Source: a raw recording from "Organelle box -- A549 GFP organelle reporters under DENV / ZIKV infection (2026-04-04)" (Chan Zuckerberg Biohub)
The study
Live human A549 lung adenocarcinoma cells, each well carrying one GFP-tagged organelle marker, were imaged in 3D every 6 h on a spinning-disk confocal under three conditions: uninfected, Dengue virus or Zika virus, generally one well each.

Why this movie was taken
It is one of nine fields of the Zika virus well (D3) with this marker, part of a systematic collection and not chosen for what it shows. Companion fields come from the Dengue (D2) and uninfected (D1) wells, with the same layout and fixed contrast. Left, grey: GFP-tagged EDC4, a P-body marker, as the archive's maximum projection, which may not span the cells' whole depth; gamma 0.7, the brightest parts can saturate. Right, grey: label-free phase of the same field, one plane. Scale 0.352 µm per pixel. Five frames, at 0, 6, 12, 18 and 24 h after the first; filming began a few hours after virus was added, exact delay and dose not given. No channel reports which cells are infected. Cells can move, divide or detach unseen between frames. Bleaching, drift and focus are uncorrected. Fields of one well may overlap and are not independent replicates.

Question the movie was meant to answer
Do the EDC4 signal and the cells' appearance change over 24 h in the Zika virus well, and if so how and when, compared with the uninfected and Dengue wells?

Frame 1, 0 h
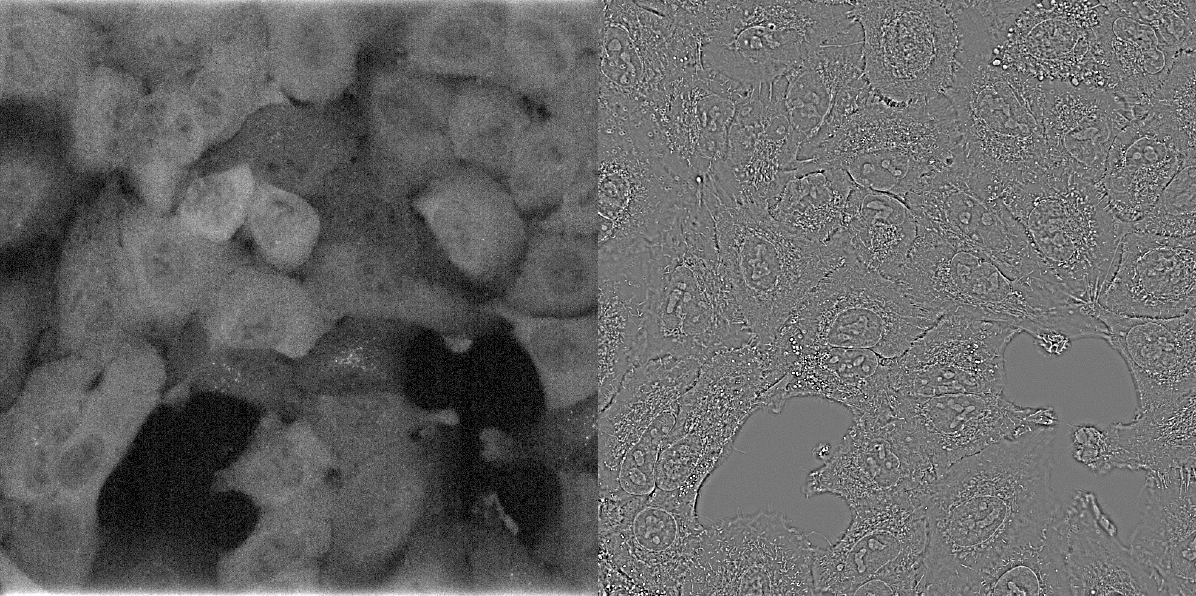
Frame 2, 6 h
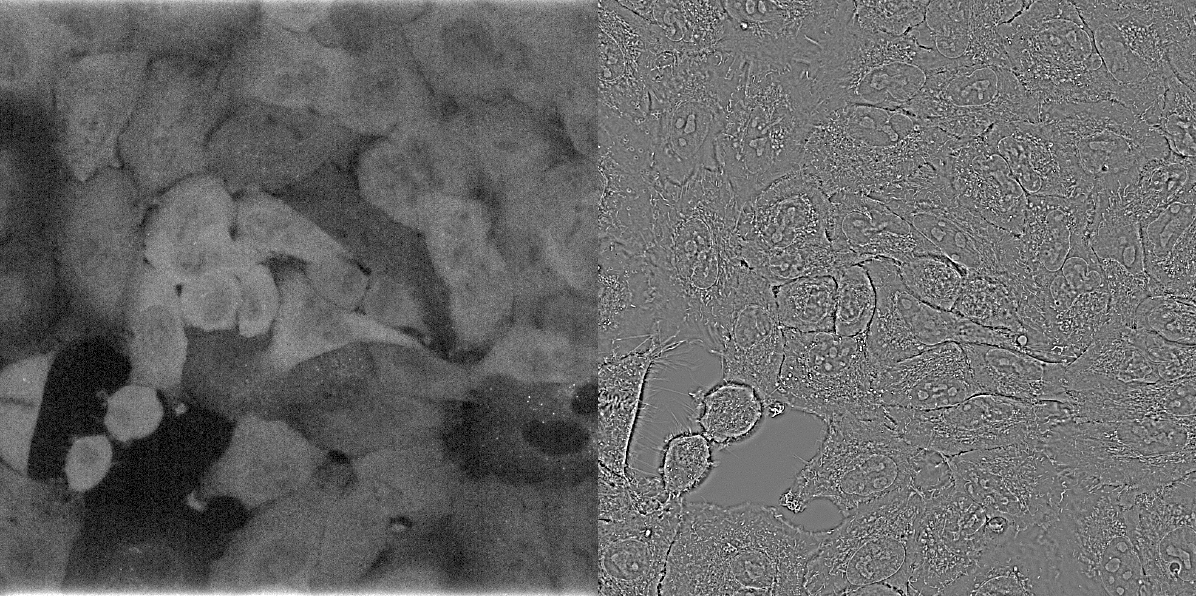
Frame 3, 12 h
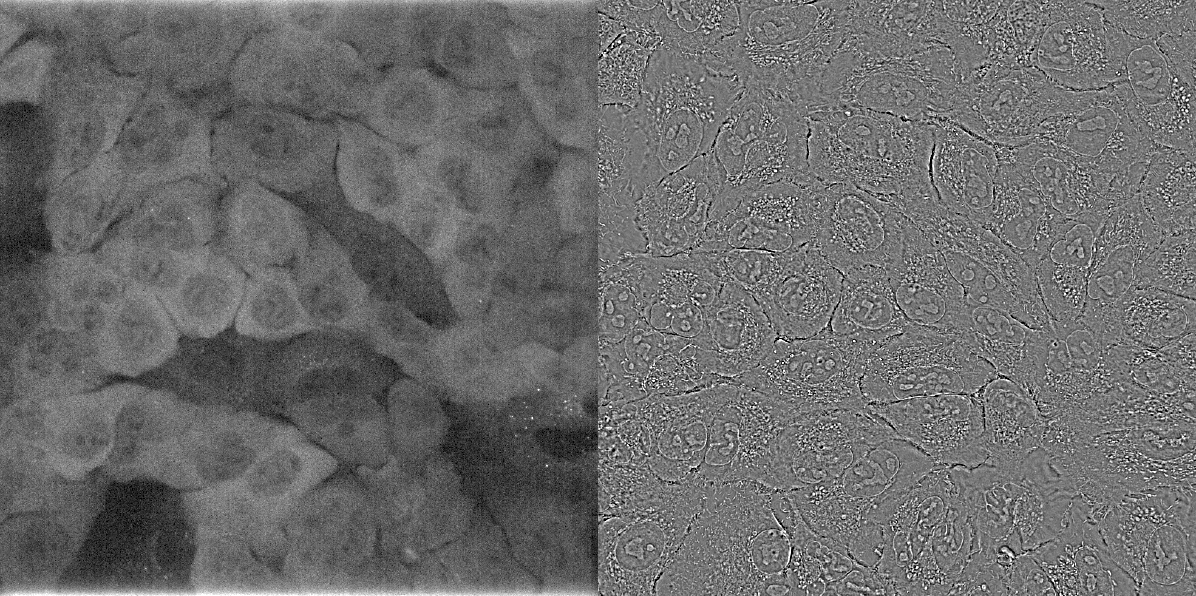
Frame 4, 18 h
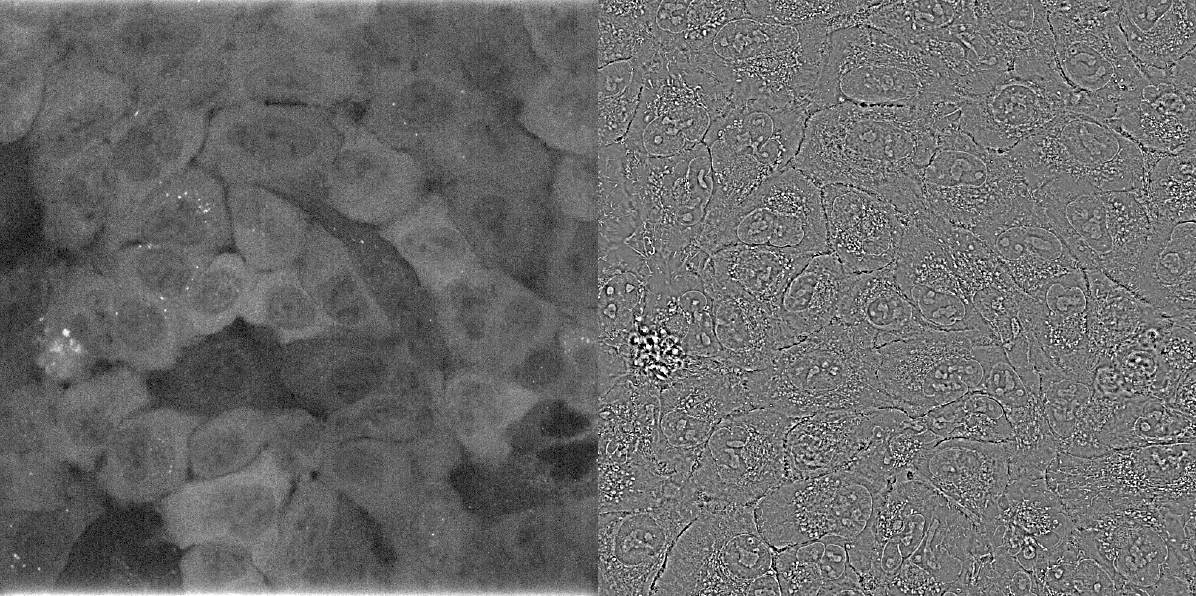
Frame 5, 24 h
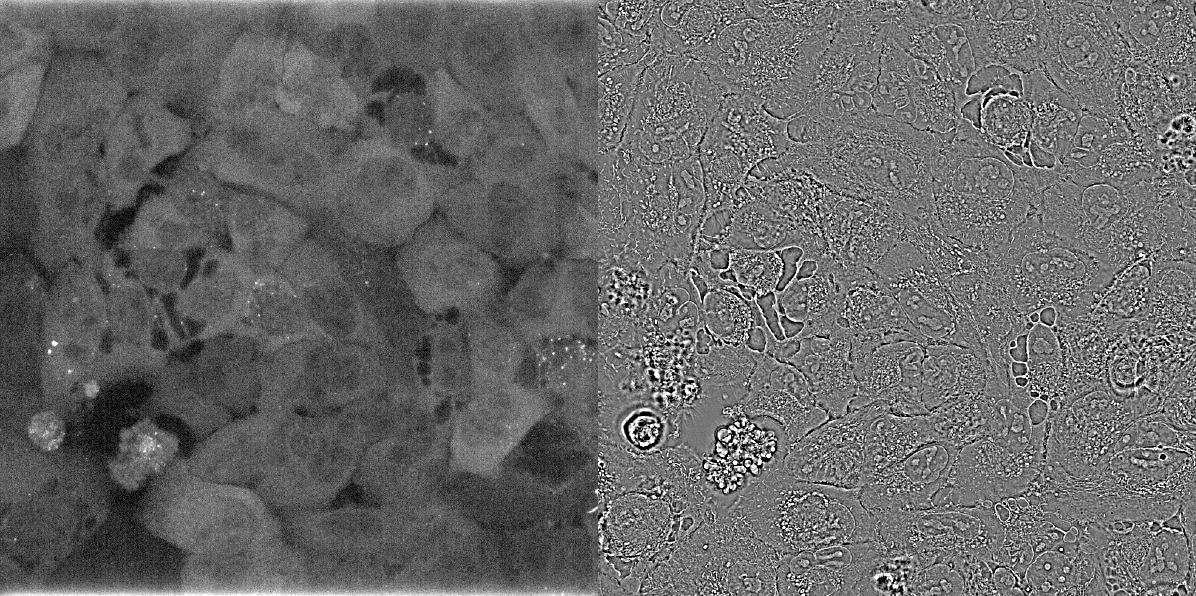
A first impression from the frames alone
EDC4-free pockets form cell-centred rosettes, probably gaps between cells rather than vacuoles. Seen: at 18 h these areas are continuous sheet. At 24 h each site has a compact cell or small group with a visible nucleus, ringed by sharp pockets that have bright outlines and smooth interiors in phase. The pockets look about as dark in GFP-EDC4 as the newly bare substrate, and fibres cross some at left of centre. Inference: in a maximum projection, cytoplasm above or below a vacuole would normally add signal, so near-substrate darkness favours gaps through much of the cell layer, although the projection may not span the full depth. A ring around one cell suggests that cell is contracting or starting to be extruded while its neighbours stay attached at a few points. Three sites arising within one 6 h interval would fit several cells reaching the same late infection stage, but large vacuoles or trapped fluid remain possible, especially for the smooth rounded chains. Similar pockets in a Dengue field argue against a Zika-only process.

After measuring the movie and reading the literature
Clear pockets ring compact cells, late in filming
Between 18 and 24 hours after filming began in one Zika virus field, small clear pockets with sharp bright edges appeared around compact cells at three places in a previously continuous cell sheet; whether they are clefts between shrinking, still tethered cells or fluid-filled spaces inside cells is not settled.

The tests that would settle this come first: membrane continuity, dextran entry, a z-stack, a viral stain and finer timing. None can be run here. The one usable test, darkness after allowing for blur, goes against the claim that the pockets in general are gaps through the whole layer: 6 of 11 are too bright and 5 of 11 fit.

What is seen is solid. At 18 h the areas are continuous sheet; at 24 h 3 of 3 sites hold compact cells ringed by smooth pockets with sharp bright phase rims. GFP there falls by more than half while nearby sheet does not.

Real gaps, including a fibre-crossed one beside the left group, read -0.10 to 0.06 of sheet signal. The upper-right pockets keep 0.28-0.33 where 0.05-0.08 is predicted; three right-chain pockets match prediction. With other kernels 5 of 11 stay too bright, 4 match and 2 are undecided; this retest is noisy, since one real gap also read high. A lone vacuole-like body in ZIKV_5 reads only 0.19, so darkness cannot separate vacuole from gap. The fibres belong mainly to the adjoining ordinary gap.

Could the raw data's handling produce it? Not the pockets themselves, since two independent channels agree. But a projection that misses part of the depth could hide a cytoplasmic roof and make a vacuole look like a gap; haze could do the reverse. A closed rim in one phase plane does not prove a closed compartment. Six-hour spacing hides the order of events.

Similar structures occur in 2 of 5 other movies: ZIKV_4 and the edge of DENV_3. ZIKV_5 has none, nor do 10 of 10 frames of two uninfected fields, which were however sparser early on. With one well per condition, a link with infection is only suggested.

I favour contraction of stressed or dying cells that remain tethered, with some clefts overlain by thin cytoplasm (about 45%). Vacuoles follow (about 33%), as Zika virus causes them in other cells. Against contraction, central GFP did not rise, one pocket passes the old cell border, and shrinkage could not be measured. Extrusion is not shown.

The record has no paper. The nearest opened paper shows influenza-infected A549 cells retracting and leaving footprints at 19-24 h; Zika virus rounding and detachment of A549 cells is known. Only the ring-like arrangement was not found described, so this is a modest variation on late cell damage.

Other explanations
1. Fluid vacuoles inside the central cell or a neighbour (about 33%). For: closed rounded compartments, thin septa, residual GFP in 6 of 11 pockets, and a lone round vacuole-like body in ZIKV_5 with rim 197 and fill only 0.19 (predicted 0.06), so a probable enclosed space can look nearly as dark. It is one example and not proven intracellular. Against: angular and crescent shapes outside the compact outline; adjoining true gap; the right chain, the most vacuole-like in shape, matches a full-depth gap in darkness.
2. Trapped fluid, blisters or a cell within a cell (about 14%). For: crescents around round bodies in ZIKV_4 and upper right. Against: several separate pockets with septa at the other sites. Not testable without z-stacks.
3. Ordinary gaps from motility or incomplete confluence (about 5%). Against: confluent at 18 h; the uninfected gaps measured lack a cell-centred ring and mostly have fainter rims (129-143, one 167).
4. Imaging or projection artefact (about 3%). Against: GFP and phase outlines agree and neighbouring areas are unaffected.

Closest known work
Nearest: PMC12528690 (opened). A549 cells 19-24 h after influenza A infection undergo apoptotic retraction and leave membrane footprints with thin actin fibres. Same: cell line, late infection, retraction. Differs: another virus, apoptosis shown there and not here, no ring of rimmed pockets in a sheet in the passages read. 
PMC9431523 (opened): Zika virus in A549; impedance falls from about 24 h after infection with cell rounding, detachment by about 60 h. Same virus and cells; no single-cell pockets in the passages read. 
PMC9555206 and PMC7508361 (opened): Zika virus causes cytoplasmic vacuoles in neural progenitors and myoblasts; both cite Monel et al. 2017. Supports the vacuole rival; other cells. PMC5470047 (Monel) could not be opened. 
PMC7810754 (opened): apoptotic MDCK cells detach from neighbours when those cannot seal; no virus. 
PMC3722119 (opened): Japanese encephalitis virus disrupts epithelial junctions late; no pockets described in the passages read. 
PMC9228372 (not opened, abstract): flavivirus NS1 disassembles intercellular junctions. 
Left as new: only the arrangement, a cell-centred ring of sharply rimmed pockets in a confluent A549 sheet.

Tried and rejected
Phase registration failed (implausible shift of 74, 87 pixels), so footprint comparison is by eye on unregistered frames. Automatic rim counts are a rough screen only. The L122 pocket merged with the adjoining bare gap in checks and is left out of the 11. Box darkness was replaced by blur matching because small pockets collect light from their surroundings. The kernel came from five gaps and was refitted on four, on the one in the same frame, and without it; predictions changed little except when it was widened 1.5-fold, which makes two pockets ambiguous. Thicker cells could add more haze than any of these.

